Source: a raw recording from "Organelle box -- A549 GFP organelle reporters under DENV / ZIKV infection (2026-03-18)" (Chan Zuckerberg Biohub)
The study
Live A549 human lung adenocarcinoma cells, each well carrying one GFP-tagged organelle marker, were imaged in 3D every 6 hours on a spinning-disk confocal, in two uninfected wells, one dengue-infected well and one Zika-infected well per marker.

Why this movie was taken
It is one field of uninfected control well A6, one of 18 control fields for this marker, for comparison with infected wells C6 (dengue) and D6 (Zika). Left: GFP-tagged RAB11A, a marker for recycling endosomes, as a maximum projection that may not span the cells' whole depth. Right: label-free phase of the same field, one plane, reconstructed from brightfield. Four frames, at 0, 6, 12 and 18 h after the first; in infected wells filming began a few hours after virus was added. Scale 0.353 µm per pixel. Fluorescence is reduced in size and shown at fixed contrast with gamma 0.7; the brightest parts can saturate. Bleaching, drift and focus are uncorrected. Cells can move, divide or detach unseen between frames. Fields of one well may overlap and are not independent replicates. Virtual-stain channels are not shown.

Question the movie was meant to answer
Without virus, how do the RAB11A signal and the cells' number, shape and arrangement compare across the 18 h?

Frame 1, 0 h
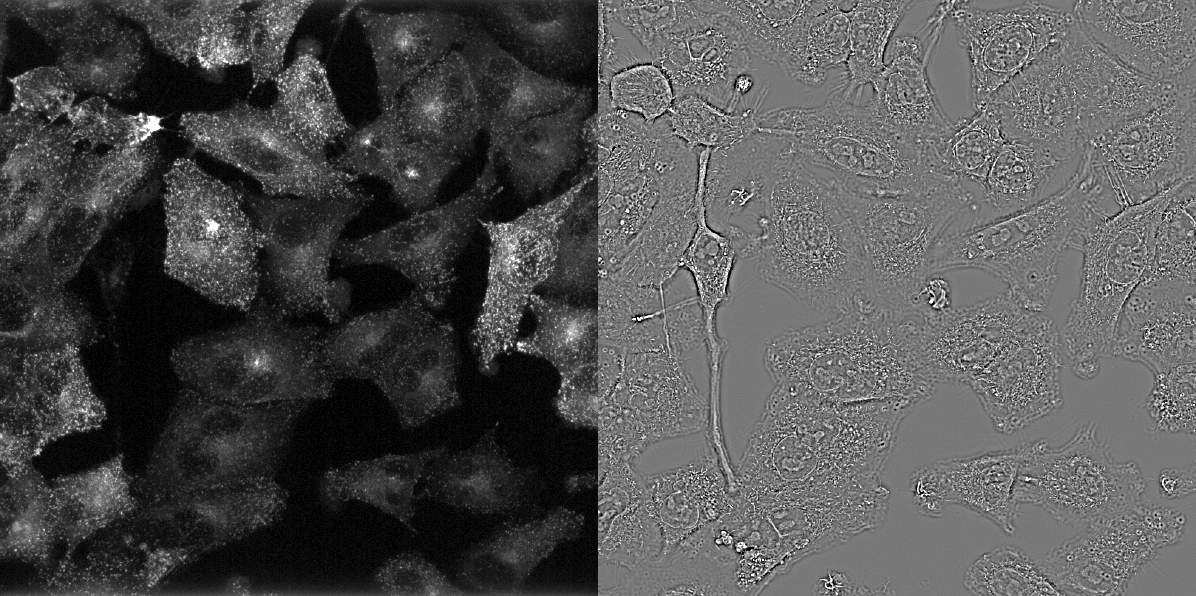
These A549 lung adenocarcinoma cells are sorting and returning membrane through recycling endosomes, which GFP-RAB11A marks. RAB11A is a small GTPase; from other work, its GTP-bound form recruits effectors such as the FIP proteins, which link these endosomes to motors. Receptors and adhesion proteins taken up from the surface pass through a compartment near the centrosome and return in carriers along microtubules and actin. Flaviviruses remodel host membranes, so this uninfected well sets how much RAB11A and cell layout vary without virus.

At 0 h the cells are mostly flat, well spread and attached in an incomplete monolayer, with bare substrate between groups. RAB11A sits on many small puncta dispersed through the cytoplasm, and several cells also hold one bright cluster beside the nucleus, probably the pericentriolar recycling compartment. In the close-up, puncta reach the cell margins and the narrow end of an elongated cell, as expected if carriers supply the periphery. Diffuse signal may be cytosolic RAB11A or out-of-focus endosomes. Brightness differs severalfold between neighbours, most simply through unequal expression of the tagged protein. One slender cell stretches long processes across a gap yet carries little signal, so shape and marker level need not go together.

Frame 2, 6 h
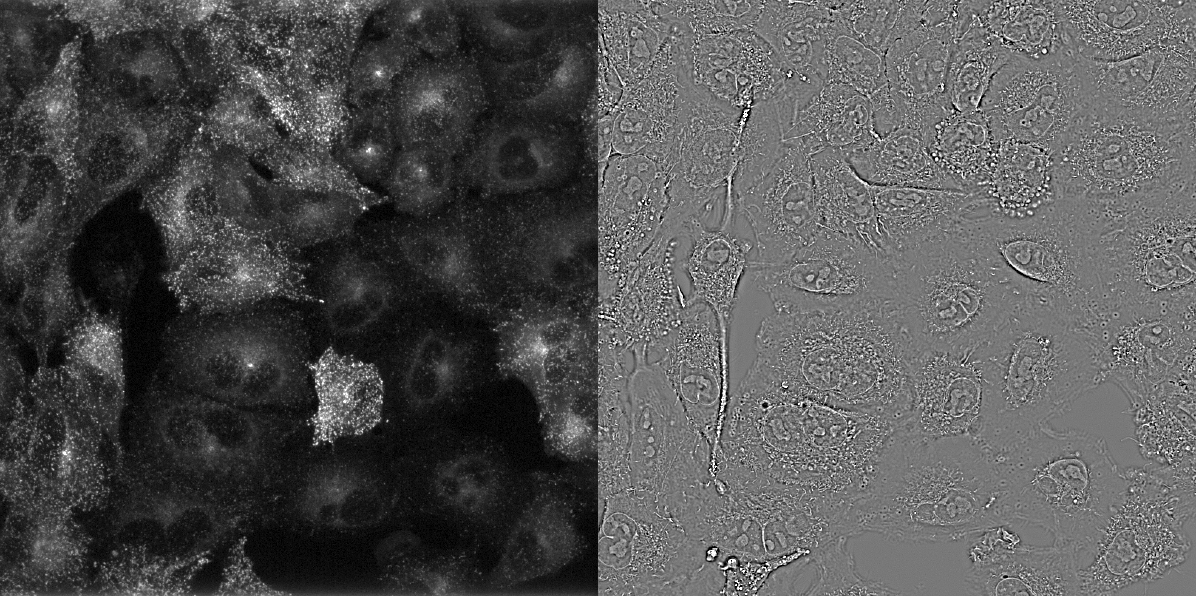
The A549 cells have spread and rearranged into a more continuous sheet: thin lamellae now cover most of the substrate that was bare at 0 h, which falls from about 11% to 3% of the field. Actin-driven spreading and migration probably account for this. Recycling endosomes could help; in other work the RAB11 effector RCP supports A549 motility [PMC5739595], but these frames do not test that. A hand count of nuclei rises from about 43 to 55, through division, cells moving in, or nuclei missed earlier.

Many cells in the newly covered area carry weaker, sparser RAB11A puncta around a dark nucleus. Flattening may have spread the endosomes thinner, or low-expressing cells moved in; the field's total signal has not dropped, so bleaching need not be the cause. Juxtanuclear clusters persist in several cells. A compact cell packed with bright puncta now sits between dim neighbours; it may be the bright elongated cell from 0 h after migrating and retracting, but its path went unseen. Two adjoining cells have filled with coarse granules absent at 0 h. The slender, weakly labelled cell keeps its lower process at nearly 70 µm, while the visible part of the upper one has lengthened from roughly 30 to 50 µm.

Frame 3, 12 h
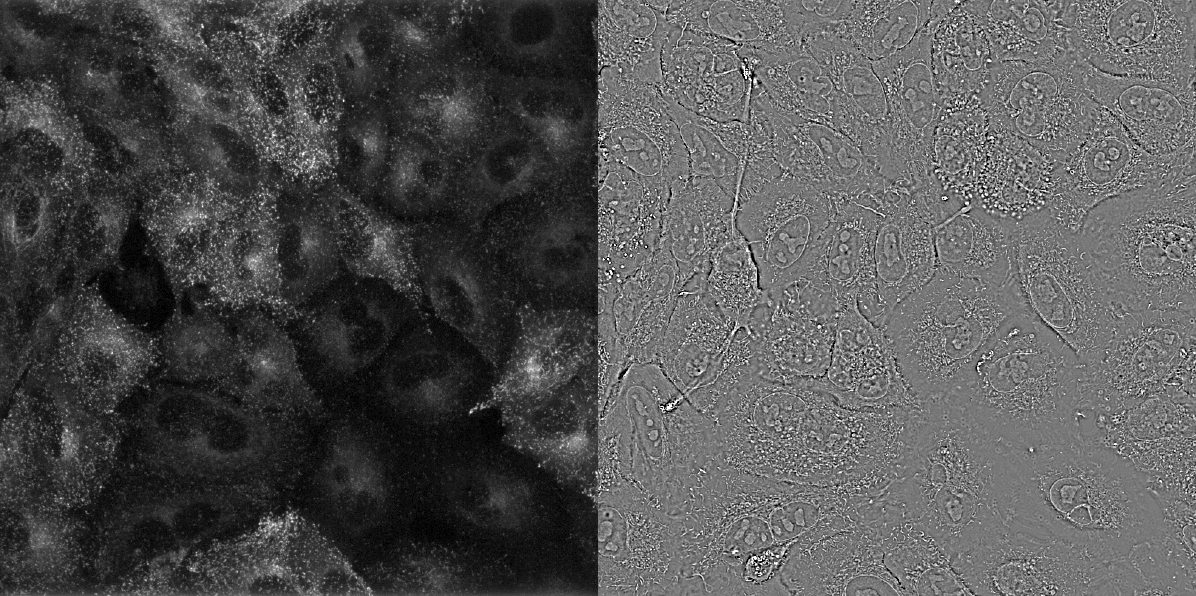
The A549 sheet is now almost closed: bare substrate is well under 1% of the field, leaving little beyond a small notch beside the bright pair. One of that pair reaches over the notch with a tapered projection holding dense RAB11A at its tip. This placement fits recycling carriers collecting at a protruding or retracting edge, but one frame cannot give its direction.

A large cell left of centre has probably divided. Two smaller cells, meeting at a straight border, share its place; each has its own RAB11A cluster where the larger cell had one, and together they hold about nine tenths of its signal. The larger cell already showed two nuclear profiles, and one of the pair also has two. Mitosis itself went unseen, so replacement by two migrating cells remains possible.

The compact, brightly labelled cell is gone from its place, which dim, flat cells now fill; it may have migrated or detached. A broad bright cell lower down more simply comes from bright cells already at that margin at 6 h. Such turnover moves local RAB11A brightness without any virus.

Several tight juxtanuclear foci have become broader glows, through a looser recycling compartment or a focus change. The slender cell is hemmed in, and its lower process is bent and shortened to about 40 µm.

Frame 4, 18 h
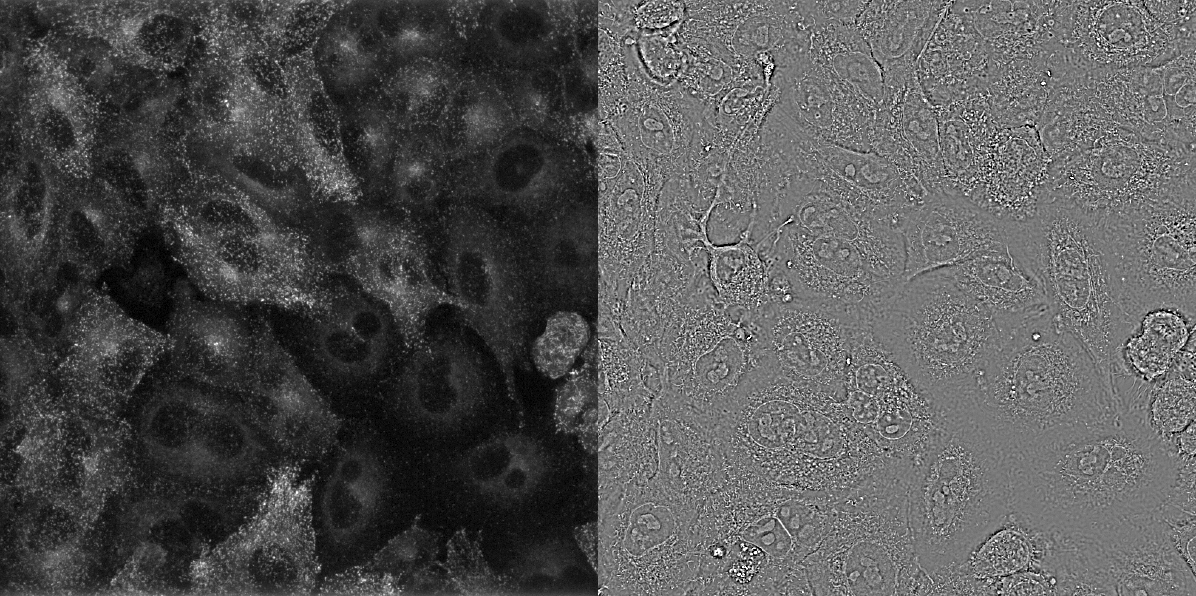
The A549 sheet stays covered, but some cells draw in while neighbours keep spreading. The bright spread pair has given way to compact cells in nearly the same place, probably the same pair after retracting, though a division could also contribute. The more exposed one is rounded and two-lobed, with thin fibres still running to the substrate beside it; RAB11A fills it as a dense mesh with no clear nucleus or central cluster. Late mitosis would explain the two lobes and lost nuclear outline; simple retraction, stacking the endosomes in projection, or early detachment could look similar. The RAB11A-tipped projection is gone, which does not reveal which way it was moving earlier. A dim neighbour has extended a tail lined with puncta toward the vacated space. Two more cells have rounded up at the upper left margin without standing out in RAB11A.

The likely daughter cells remain side by side, each with a RAB11A cluster. The slender cell has lost its lower process and sprouted short branches, with its upper process now curved. In dim cells nuclei stand out more sharply and juxtanuclear glows are fainter, perhaps through focus, but tight clusters persist elsewhere. Across 18 h, scattered puncta persist, while clustering, brightness and cell shape vary without virus.

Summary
RAB11A, a small GTPase, sits on recycling endosomes that return internalised membrane and receptors to the cell surface, from other work along microtubules and actin. At 0 h these uninfected A549 cells form an incomplete monolayer. Their RAB11A lies on scattered puncta, and some cells add a bright juxtanuclear cluster, probably the pericentriolar compartment. By 6 h lamellae cover most of the bare substrate, and many central cells carry weaker, sparser signal. By 12 h the sheet is almost closed, one large cell has probably divided into two that each hold a RAB11A cluster, several tight clusters have become diffuse glows, and one bright cell concentrates RAB11A in a projection tip. By 18 h that projection is gone and compact, densely labelled cells, one of them two-lobed and perhaps in late mitosis, occupy nearly the same place, while most cells remain spread. Recycling carriers may support spreading by returning adhesion proteins, but the movie does not test this. Six-hour gaps hide the paths of cells.

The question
This movie answers it partly. All four frames show punctate RAB11A throughout the cytoplasm and severalfold brightness differences between cells. The field's mean signal stays within about 7% of its starting value, but becomes more even: the brightest 1% falls by about a quarter and compact bright foci are fewer at 12 and 18 h. A second field of this well shows the same trend, while one from well B6 does not lose its brightest signal. Expression, cell exchange, bleaching and focus cannot be separated. Hand counts give roughly 43, 55, 54 and 58 nuclei, uncertain by several each, so the rise is mainly before 6 h; apart from the one probable division, division cannot be told from immigration. Bare substrate falls from about 11% to 3%, 0.2% and 0.1%, with a few cells rounding up at 18 h. Three other uninfected fields also closed most or all of their gaps. Without a comparison with wells C6 and D6 this movie shows nothing about infection.

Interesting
First, one spread cell left of centre shows two nuclear profiles in all four frames, including 0 h, so this did not arise during filming. Several other cells have paired or lobed nuclei, as do cells in other uninfected fields. Failed cytokinesis or fusion could produce this, and RAB11 helps complete division in HeLa cells [PMC12395799]. Confidence is moderate that it is one cell, low on cause. A DNA and membrane stain, frequent imaging and untagged controls would test it.

Second, two neighbouring cells in the upper right lack coarse granules at 0 h, are packed with them at 6 and 12 h, and show them less distinctly at 18 h, without matching RAB11A brightness. These could be lipid droplets or stress vacuoles; lamellar bodies seem less likely, because in one study A549 cells had only lipid droplets at 11 days and lamellar bodies by 21 days of culture [PMC5085087], though this culture's age is unknown. Confidence is moderate in the granules, low in identity. BODIPY, ABCA3 and LysoTracker would separate these.

Third, the slender cell stays weakly labelled while its lower process shortens and disappears, its upper one lengthens then curves, and short branches form. It may be a distinct state or a cell failing to spread as neighbours crowd it. Confidence is high in the shape change, low in the explanation. Tracking with actin and viability dyes would help.

